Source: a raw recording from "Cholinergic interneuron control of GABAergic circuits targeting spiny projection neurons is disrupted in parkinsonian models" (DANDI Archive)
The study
The authors compare striatal circuits in healthy mice and Parkinson's disease models, asking how acetylcholine from cholinergic interneurons acts on the GABAergic interneurons that regulate spiny projection neurons.

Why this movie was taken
It is one of many repeated trials collected to compare electrically evoked acetylcholine release between control and model mice. This is a model mouse (male C57BL/6; file keywords include dopamine depletion; mouse 2, slice 1, field 3, trial 2), in a live 280 µm sagittal slice. Any drug in this trial is not specified. Two-photon imaging shows GRAB-ACh3.0, a membrane sensor that brightens on binding extracellular acetylcholine. Left: fluorescence, fixed contrast. Right: dF/F against the 3 s before the pulse, from -20% (black) to +150% (white). The disc is 50 µm across; black corners and central dot are unscanned. Clip 0 to 11.66 s, 228 frames, about 51 ms apart. One electrical pulse is logged at 4.95 s, from a bipolar electrode outside the field. Three-frame and spatial smoothing limit fine detail; flicker is photon noise; motion and bleaching are uncorrected. The view may be rotated or mirrored.

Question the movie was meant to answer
Does the sensor signal change around a single electrical pulse in this field and, if so, when, where, by how much and for how long?

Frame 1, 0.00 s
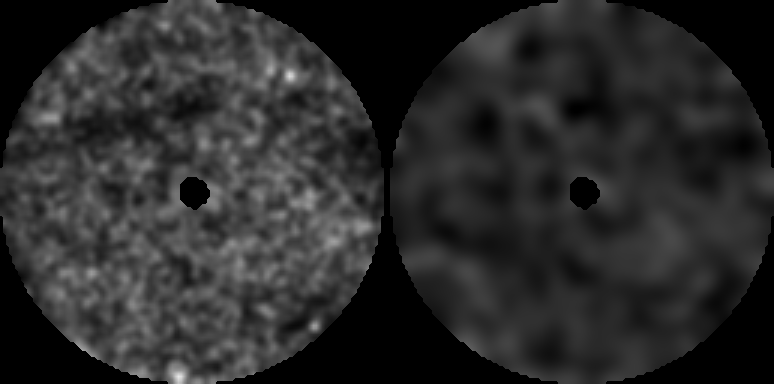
Striatal neuropil fills this 50 µm field in a dopamine-depleted mouse: a dense mesh of dendrites, axons and terminals. GRAB-ACh3.0 coats membranes here, so its fluorescence reports acetylcholine outside cells, though which cells carry it is not stated. The fine, nearly continuous signal fits labelled neuropil; the dim bands and gaps are probably unlabelled somata, fibre bundles or vessels, and the few bright spots could be sensor-rich membrane or debris.

In the striatum, acetylcholine comes mainly from cholinergic interneurons, sparse cells with enormously branched axons, many of which fire spontaneously even in slices. Acetylcholinesterase destroys the transmitter quickly, so ambient levels reflect ongoing release against breakdown. Released acetylcholine excites several GABAergic interneurons through nicotinic receptors, and they in turn inhibit spiny projection neurons. Dopamine, through D2 receptors, normally restrains cholinergic interneurons, so losing it may alter release. The pulse at 4.95 s should depolarize cholinergic axons directly, testing how much they can release at once.

For now the tissue is unstimulated. dF/F sits near zero, with shallow, scattered patches that look like photon noise, and no organized release site stands out. Zero here means the tissue's own baseline, so tonic acetylcholine may already occupy some sensor.

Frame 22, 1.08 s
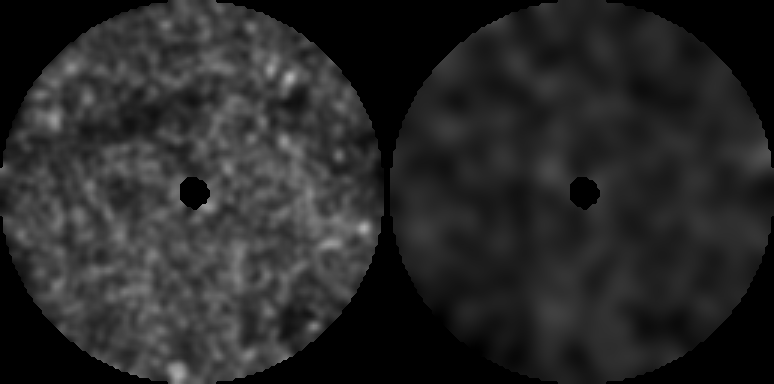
Extracellular acetylcholine shows no synchronized release over this first second, although the sensor's resting signal is not perfectly flat. Mean dF/F slides from about 6% to 3-4% across the whole field, and patches on top of it move from frame to frame without growing, spreading or recurring at one site. The deeper patches at the start are gone by 0.21 s, which supports reading them as photon noise, worse in the first frame because it has fewer neighbours to average with. The strongest spot, at the rim at 0.62 s, fades within a frame.

A smooth decline shared by the whole field at the start of illumination fits sensor bleaching better than falling acetylcholine, though a slow loss of tone would look similar.

The cholinergic axons need not be silent. Interneurons in slices typically fire a few times per second, and if their overlapping axons fire out of step here, their small releases would probably blend into a steady tone, further smoothed by the sensor's own kinetics. What the frames do argue against is a large, synchronized spontaneous release.

The dim band and several bright spots hold their places, so the field shows no drift that could mimic a response.

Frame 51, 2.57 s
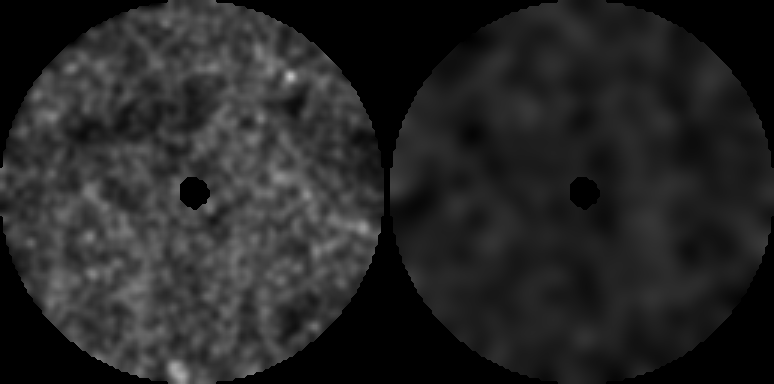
Extracellular acetylcholine again shows no release event between 1.08 and 2.57 s. Faint patches of sensor signal differ from one moment to the next, and none brightens and then fades at a fixed site as a burst from a local cluster of cholinergic terminals might. Brief release from single varicosities could still be hidden by noise and smoothing.

From about 1.95 s the tissue is inside the window that defines zero dF/F, so values near zero are now partly built in. The earlier frames fall outside that window and sit higher: resting sensor fluorescence has dropped by about 5% since the clip began, fast at first and then more slowly. The same early decline appears in control-mouse recordings from this study, so it most likely reflects bleaching under the laser rather than a loss of cholinergic tone peculiar to this slice, although bleaching and falling tone cannot be separated here. In this dopamine-depleted slice, any altered tone would be absorbed into the baseline, so the pulse will test evoked release, not absolute acetylcholine.

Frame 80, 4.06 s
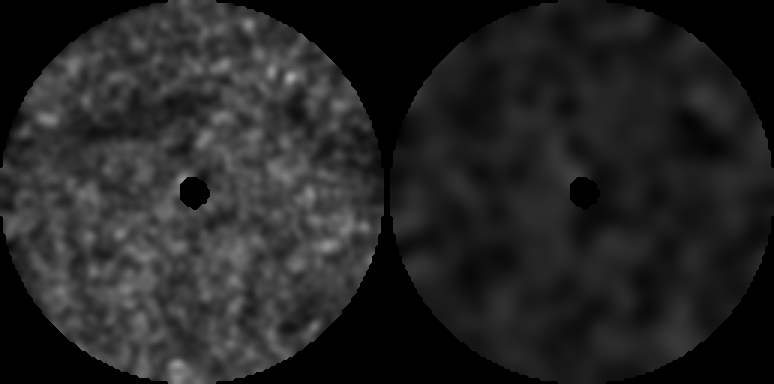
Extracellular acetylcholine stays at its resting level through 4.06 s, so the cholinergic axons still show no synchronized release in the second before the pulse. One small patch of sensor signal near the centre brightens at 3.54 s but is absent at 3.29 s and 3.80 s. It is barely stronger than other passing patches, so it cannot be told apart from photon noise, although a brief release from a few varicosities would look similar.

The quiet has a practical meaning for the test. In other slice work, cholinergic terminals release less to a second stimulus soon after a first, partly because acetylcholine acts back on their own M2/M4 autoreceptors. With no large release visible beforehand, the terminals are probably not freshly depressed by a field-wide burst, though ongoing tonic firing could still hold some of that brake on. The dim band and brighter structures remain in place, so the same neuropil will be compared before and after stimulation.

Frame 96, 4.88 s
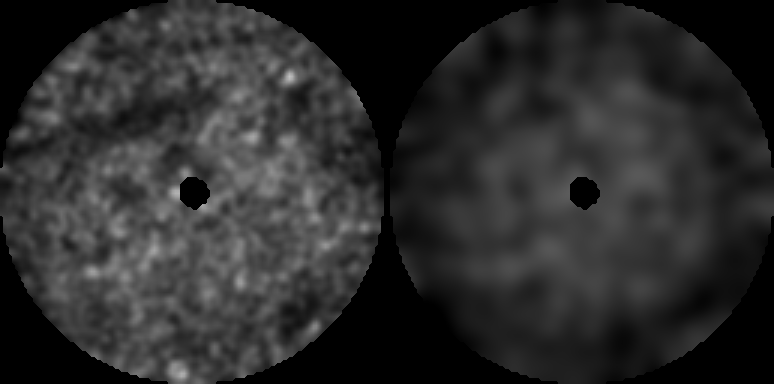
Acetylcholine now appears to be rising across much of the field, probably the leading edge of the evoked response. Sensor dF/F stays near zero through 4.83 s, then at 4.88 s climbs to roughly 20-25% over a broad central area. The rise is far wider than earlier noise patches, and the tissue landmarks have moved by little more than 0.1 µm, so a shift in position is an unlikely cause.

The label precedes the logged pulse at 4.95 s, but the three-frame smoothing mixes a quarter of the next scan into this frame, enough to explain the signal, so spontaneous release need not be invoked. The rim remains at baseline; if the disc is scanned from rim to centre, the centre was simply sampled later, so this need not be a central source or outward diffusion.

The likely cause is near-synchronous firing of cholinergic axons, opening calcium channels and releasing vesicles from many varicosities. Dopamine-depleted terminals would thus remain releasable, though peak size and clearance are still unknown.

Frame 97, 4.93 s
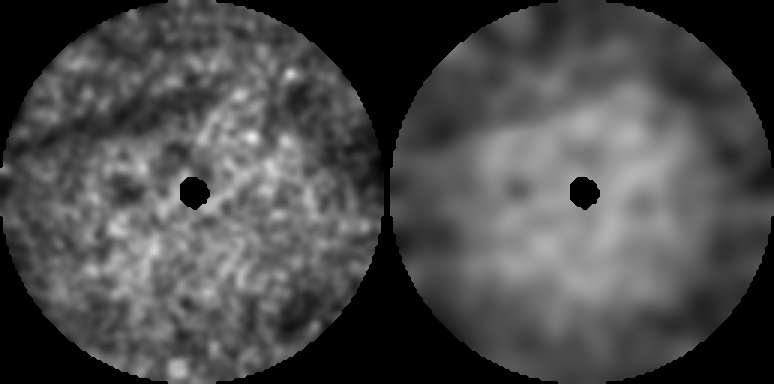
Acetylcholine is now flooding the neuropil, confirming the rise at 4.88 s as the start of a real, field-wide response. In one frame, sensor dF/F climbs from about 20-25% to roughly 75-80% across the central region, and the rim begins to follow at about 20-25%. So steep and broad a rise fits many varicosities releasing nearly together better than acetylcholine spreading from one site. The slope partly reflects the sensor's own binding kinetics and frame averaging, and the lagging, roughly circular rim still fits scan order.

The tissue also begins to shift, by about 0.35 µm, as the response starts. So small a movement can sharpen or blur local edges but cannot produce a field-wide gain of this size, and its cause, mechanical or physiological, is not shown.

The response is uneven. Two small spots beside the centre rise less and were already weak at 4.88 s; one matches a dim spot in the resting fluorescence. The dim band also borders the strong signal. These are probably somata or fibres with little sensor, where background light dilutes dF/F, rather than places acetylcholine cannot reach.

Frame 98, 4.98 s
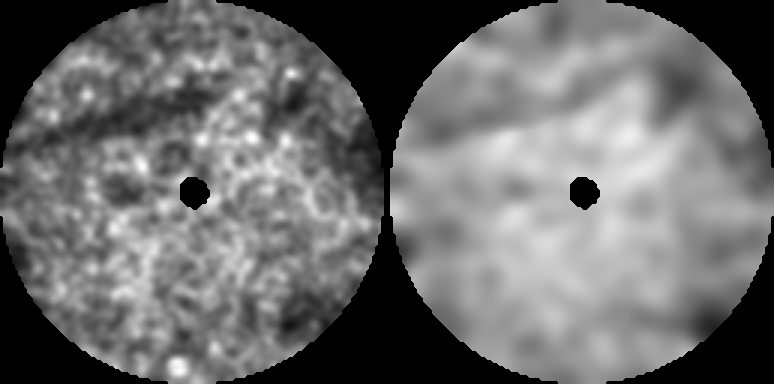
Acetylcholine has now reached sensor across nearly the whole field, and the rise is slowing in the centre. Central dF/F climbs from about 75-80% to roughly 105-110%, a smaller step than the one before, while the rim jumps from about 20-25% to around 70%. This rapid catch-up strengthens the scan-order explanation and argues against a central source; three-frame averaging stretches what may be an almost step-like rise.

The slowing probably means that the main release is over and sensor binding is approaching its peak, although partial sensor saturation could also contribute.

Tissue structure now accounts for some of the remaining unevenness. The weakest parts of the dim band reach only about 65%, and dark patches near the edge about 50%, matching places poor in sensor. Left of centre, brighter outlines surround dark profiles roughly 5 µm wide, small for whole striatal somata, so thick dendrites, fibre bundles or cell edges are also plausible.

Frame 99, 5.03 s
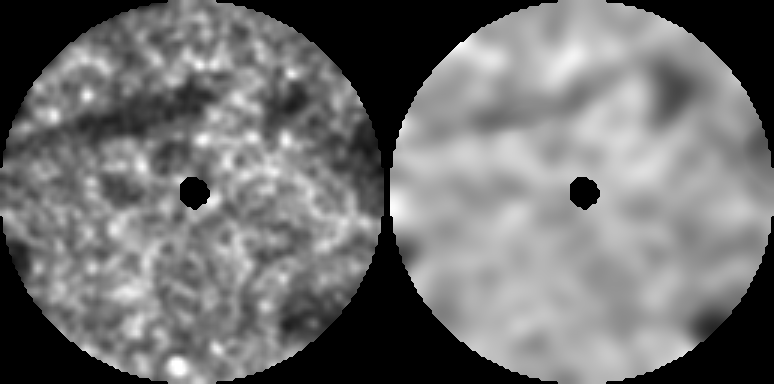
Acetylcholine signalling has reached its crest across the field, averaging about 92% dF/F and now nearly even from centre to rim. The outer neuropil catches up, from about 70% to just under 90%, while the centre slips from about 105-110% to 95-100%. That convergence fits varicosities throughout the field releasing together, sampled at slightly different times by the scan. It leaves little reason to invoke a wave spreading from the centre.

Release from a single pulse is probably already over. Acetylcholinesterase can clear the transmitter within milliseconds, whereas GRAB-ACh3.0 lets go more slowly, so this crest likely reports sensor still occupied rather than continuing release. The small central dip alone does not yet establish decay.

The weakest parts of the dim band and the dark patches toward the edge still respond least, again matching weak resting fluorescence. Several patches in the outer neuropil reach 130% or more. They stand too far above their surroundings to be photon noise, and the roughly 0.45 µm shift of the tissue since the pulse is too small to create them. They could mark locally stronger release or a better ratio of sensor to background light, which this trial cannot separate.

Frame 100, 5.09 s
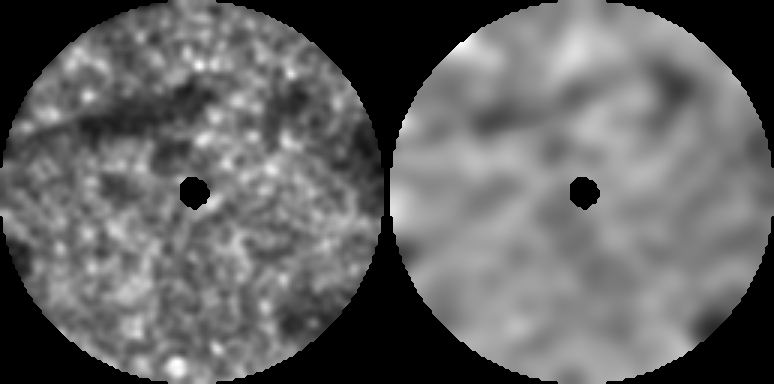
Acetylcholine is now being cleared faster than it is released, so the small central dip at 5.03 s looks like the start of a real decline. Within one frame, sensor dF/F in the central neuropil falls by about 20 points and in the outer neuropil by about 12, leaving centre and rim level at roughly 75%. The fall is broad and far larger than the flicker. The centre leads slightly, as it did on the way up, which again fits scan order rather than faster local clearance.

Acetylcholinesterase, helped by diffusion, is the likely cause: in other striatal slices, inhibiting the enzyme lengthens the decay of this sensor's signal without detectably changing the peak after one pulse [PMC13449880]. The transmitter itself may have fallen further than the sensor shows, because bound GRAB-ACh3.0 must still release it. Nothing suggests a second wave of release prolonging the peak in this dopamine-depleted slice.

The same outer patches that led at the crest remain strongest. Low baseline fluorescence does not explain them, since the dimmest tissue responds least, so local differences in release or in sensor density relative to background remain open.

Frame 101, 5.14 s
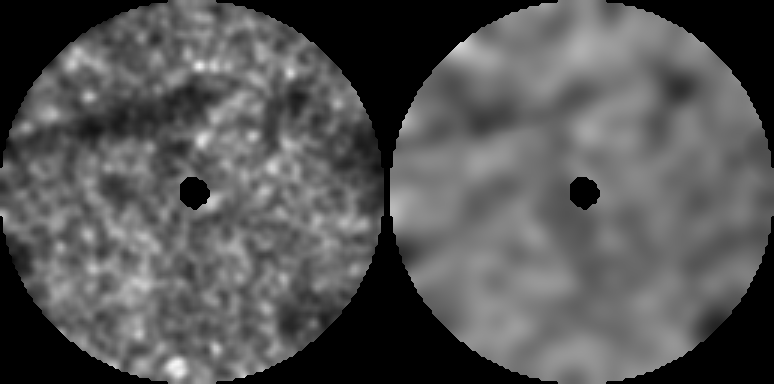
Clearance continues across the whole neuropil, which confirms the decline that began at 5.09 s. Sensor dF/F falls by roughly another 17 points, to an average near 58%, similar from centre to rim but lower in patches beside the centre. A little over a third of the crest is therefore lost within some 100 ms.

The dim band falls with its surroundings. The stronger upper and rim patches still stand about 30-40 points above the average, yet they fade too, so no site holds its signal as sustained release would. Such a shared decline fits acetylcholinesterase acting throughout the tissue, with diffusion helping, better than transmitter draining toward one edge. The fall is set by sensor unbinding as well as clearance, so free acetylcholine was probably lower still.

For nearby GABAergic interneurons, the signal would thus be a brief nicotinic pulse, though their responses are not imaged here. Whether dopamine depletion changed this speed needs the control mice.

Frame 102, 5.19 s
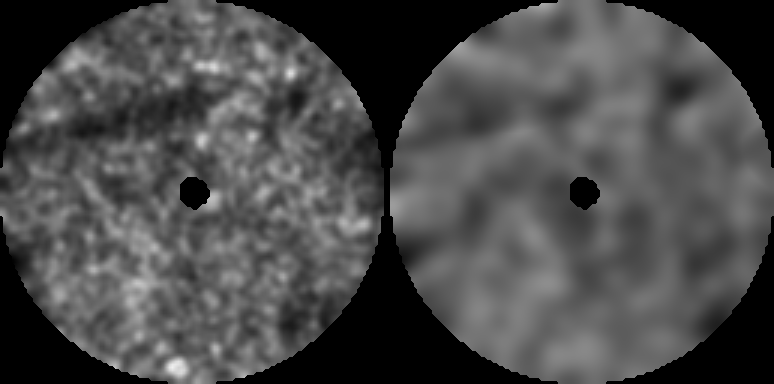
Acetylcholine signalling keeps fading throughout the neuropil, with sensor dF/F down another 14 points to an average near 45%, and roughly 25-35% in patches beside the centre. About half of the crest is now gone some 150 ms after it. Successive losses are shrinking, as expected if the fall roughly follows the amount of sensor still occupied, though a few frames cannot establish an exponential.

Free acetylcholine may by now be largely hydrolysed, leaving GRAB-ACh3.0 unbinding to set the pace. Yet this sensor fades more slowly in some other fields of the study, so unbinding alone does not fix the rate everywhere, and remaining transmitter or its clearance may still matter. The dim band and dark edge patches remain lowest, while the brighter left rim fades with everything else, so no terminal cluster visibly keeps releasing. The darker patches near the centre partly fit its earlier decline and partly noise, rather than local pockets of faster breakdown.

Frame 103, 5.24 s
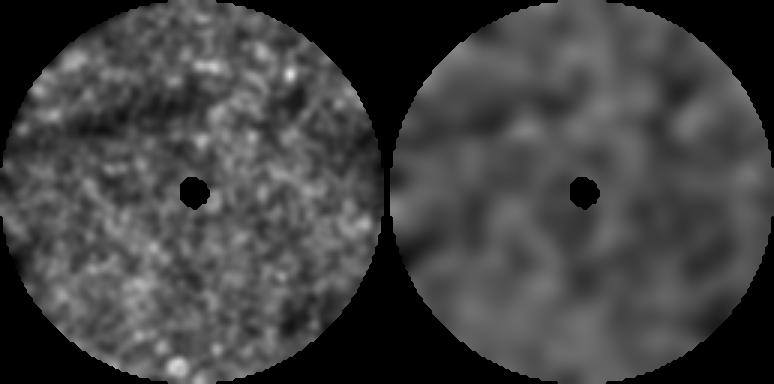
Acetylcholine signalling is still fading across the neuropil, but more slowly. Sensor dF/F slips by roughly another 11 points, to an average near 34% with little difference between centre and rim. Steps of about 17, 14 and now 11 points strengthen the case for a decay that slows as less sensor remains occupied. A little over a third of the crest persists some 200 ms after it.

This tail probably combines GRAB-ACh3.0 letting go of bound transmitter with residual acetylcholine still being broken down. It need not mean that nicotinic receptors on GABAergic interneurons are still being driven.

The patch just below the dim band stays above its surroundings, as it has since the onset, by an amount that shrinks as the whole response shrinks. That persistence is more than flicker, but its decline with the rest fits a locally larger response better than lingering release. The weakest edge patches still match sensor-poor tissue.

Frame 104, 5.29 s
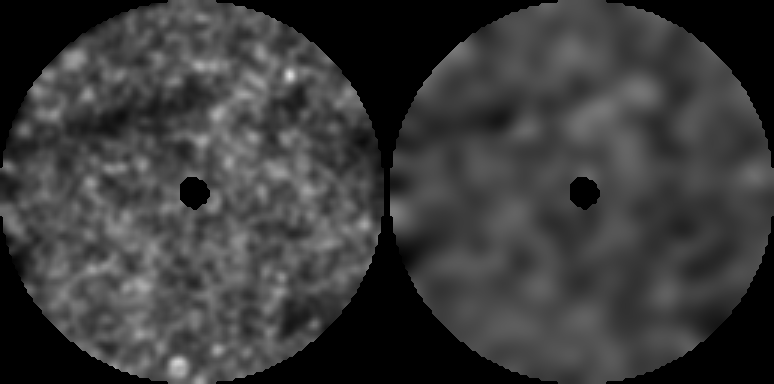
Acetylcholine signalling keeps subsiding towards rest. Sensor dF/F loses roughly another 8 points, leaving an average near 26%. A little over a quarter of the crest remains some 260 ms after it. The signal has roughly halved about every 135 ms, at similar speed from centre to rim, which fits a single decay shared across the tissue, though residual release or slow clearance at a low level could hide within it.

The tissue between the centre and the upper rim, including the patch just below the dim band, still runs above average. It has done so from the onset and dims with the rest, so it looks like neuropil with a larger response rather than terminals that keep releasing. Weaker local differences continue to reshuffle like flicker. The dim band and sensor-poor edge patches stay lowest.

The neuropil has not yet returned to baseline, so the full duration is still open. The tail may reflect sensor unbinding as much as transmitter still present, so it is a poor guide to continued transmission to GABAergic interneurons.

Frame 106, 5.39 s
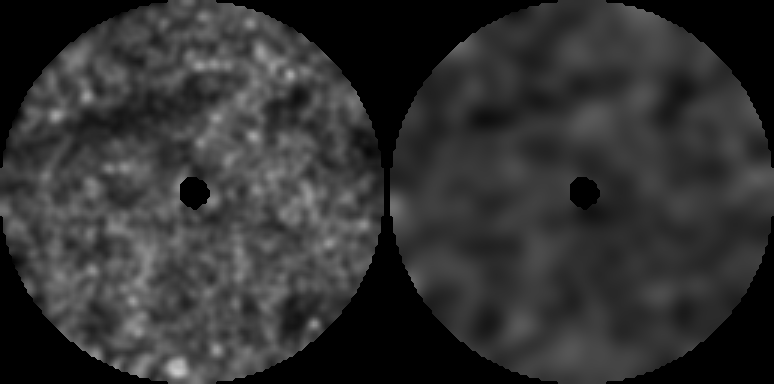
Acetylcholine signalling has nearly subsided, with sensor dF/F now averaging about 15%, down from 26% at 5.29 s. Roughly 16% of the crest remains some 360 ms after it, close to what a halving time of about 135 ms predicts. The tail therefore needs no separate slow phase so far, such as prolonged release or failing breakdown, although a small one could hide in the noise.

The stronger tissue between the centre and the upper rim is still slightly brighter than its surroundings but has lost most of its signal along with them, so it still gives no good evidence of terminals that keep releasing. Scattered spots, including one beside the centre and sensor-poor tissue near the upper rim, are already near zero.

The neuropil as a whole remains above rest, with no undershoot, so the cholinergic axons show no visible pause in tonic release yet; sensor still unbinding could mask one.

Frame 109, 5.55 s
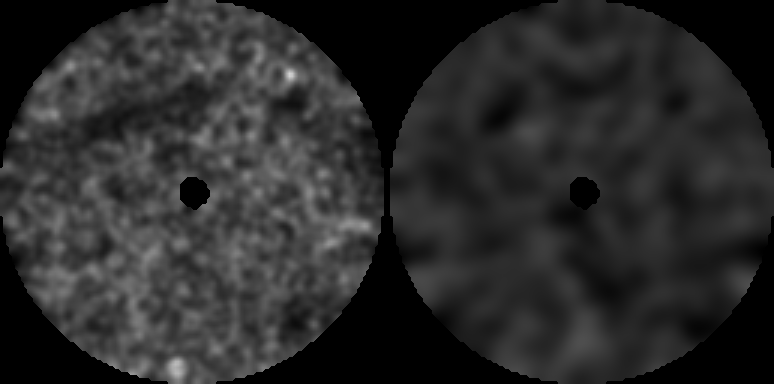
Acetylcholine signalling has almost returned to its resting level about 520 ms after the crest. Sensor dF/F eases from about 15% to an average near 7%, in steps now close to the flicker. One shared decay, halving about every 135 ms, still describes most of the return. Resting fluorescence was already drifting slightly below zero just before the pulse, however, so the true remainder is nearer 8-9 points, a little more than that decay predicts. A small slower component, from residual acetylcholine or from the sensor, is therefore possible.

The brighter patch between the centre and the upper rim has now faded toward its surroundings, further weakening the case for a lingering release site. A small spot along the dim band dips below zero at 5.44-5.50 s, then partly recovers. It lies in sensor-poor tissue, where few photons make dF/F less certain, so it is not good evidence of locally reduced acetylcholine. A pause in tonic cholinergic firing should lower the sensor signal more widely, and no such field-wide undershoot appears, though a small one could be hidden.

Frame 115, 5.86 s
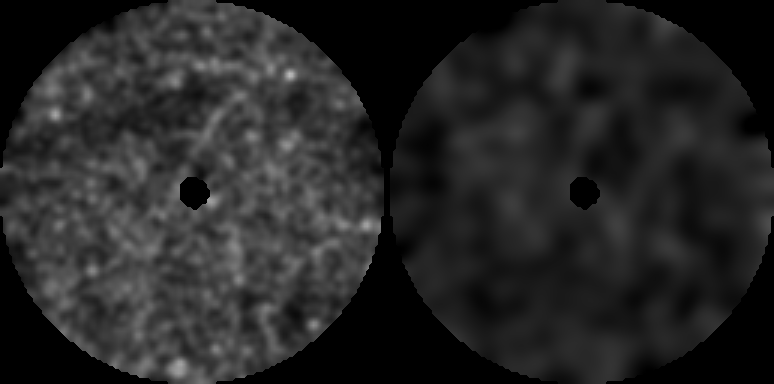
Extracellular acetylcholine has returned close to its resting level, completing most of the recovery about 0.8 s after the crest. Sensor dF/F eases from roughly 7% to an average near 1%, with no second release. Set against the slow downward drift of resting fluorescence, about 2-3 points may remain, so a faint slow tail of residual acetylcholine or occupied sensor is possible, though it depends on how the drift is extrapolated.

The tissue is also still returning from the small shift that came with the pulse: it was displaced by about 0.45 µm near the crest and remains about 0.2 µm away. Thin processes, probably fine dendrites or axons, look clearer above and below the centre, but the one above matches structure already present before the pulse, so neither neurite growth nor a new focal change need be assumed. Patches at the left rim fall below zero by little more than the flicker, which is not good evidence of a pause in cholinergic firing. The displacement is too small to create the field-wide rise and decay, which remain secure.

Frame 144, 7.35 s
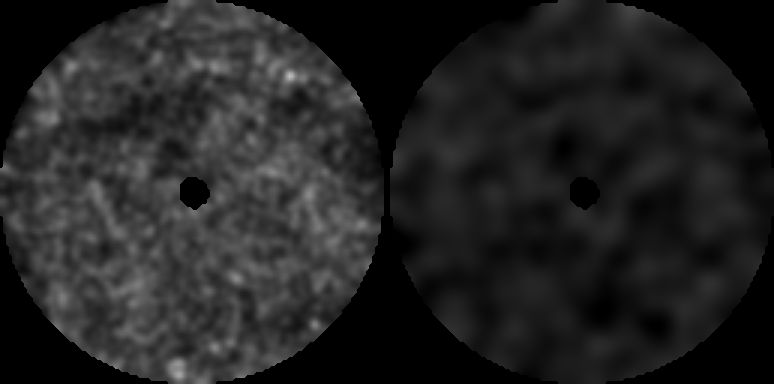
Extracellular acetylcholine shows no second release or rebound from 6.11 to 7.35 s, and any remaining evoked signal has faded into the baseline. Mean sensor dF/F slides from about -1% to -3%, along the same slow downward course seen before the pulse. That course fits continuing sensor bleaching, so the values below zero need not mean that acetylcholine fell below rest. A patch below and to one side of the centre brightens at 6.37 s but is gone by 6.57 s, so it counts as flicker.

No field-wide undershoot stands out from this drift. If the pulse made cholinergic interneurons pause, ambient acetylcholine fell too little or too briefly to detect here. In other work dopamine promotes such pauses through D2 receptors, and pauses are lost after chronic nigrostriatal lesions [PMC12187130], so depletion might weaken one, but this trial cannot test that.

The tissue continues to settle from its shift at the pulse, with its displacement falling below 0.2 µm, and the left-rim dip has not persisted, further weakening it as evidence of reduced release.

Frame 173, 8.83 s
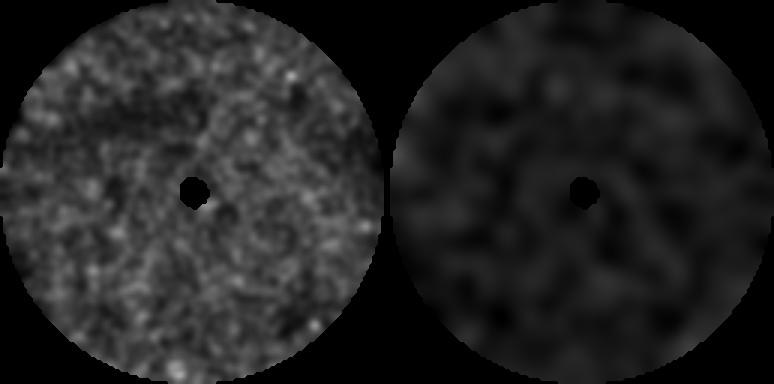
Extracellular acetylcholine shows no late release or distinct undershoot through 8.83 s, almost 4 s after the pulse. Mean sensor dF/F lies about 3-4% below zero, continuing the slow decline seen from the start of the clip. A patch beside the centre at 7.60 s and another near the dim band at 8.32 s are each gone by the next view, about 250 ms later, so neither can be told apart from flicker.

The pulse therefore produced one brief transient, with no lasting change in ambient acetylcholine that can be separated from the drift. Bleaching is its likeliest cause, because control-mouse recordings sink in the same way, but a small fall in tone could hide beneath it. Tonic release probably continues against acetylcholinesterase, although unsynchronized firing would be hard to see here.

The tissue is now within about 0.1 µm of its position before the pulse. Whether the terminals have recovered their full capacity to release cannot be judged without a second pulse.

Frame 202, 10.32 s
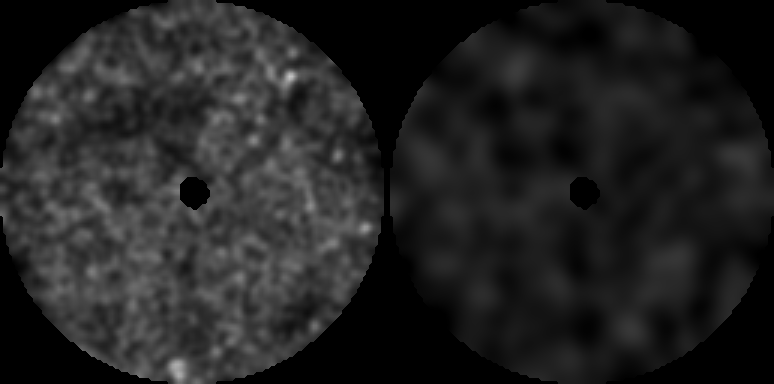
Extracellular acetylcholine shows no new release through 10.32 s, more than 5 s after the pulse, so ongoing release and breakdown still appear balanced. Mean sensor dF/F has flattened near -4%, as expected if bleaching slows, and its brighter and darker patches change place without building into a release event or a distinct undershoot. A dark spot beside the centre at 9.35 s is gone by 9.55 s, so it is not evidence of locally reduced acetylcholine.

The tissue is now steady to within about 0.05 µm of its position before the pulse. A thin process, probably a neurite, looks clearer in some frames than others, but photon noise explains most of that variation without tissue wobble or neurite remodelling. The brief rise at the upper rim at 9.09 s lasts only a few frames at most and is little stronger than the largest noise patches elsewhere, so it is not good evidence of local release.

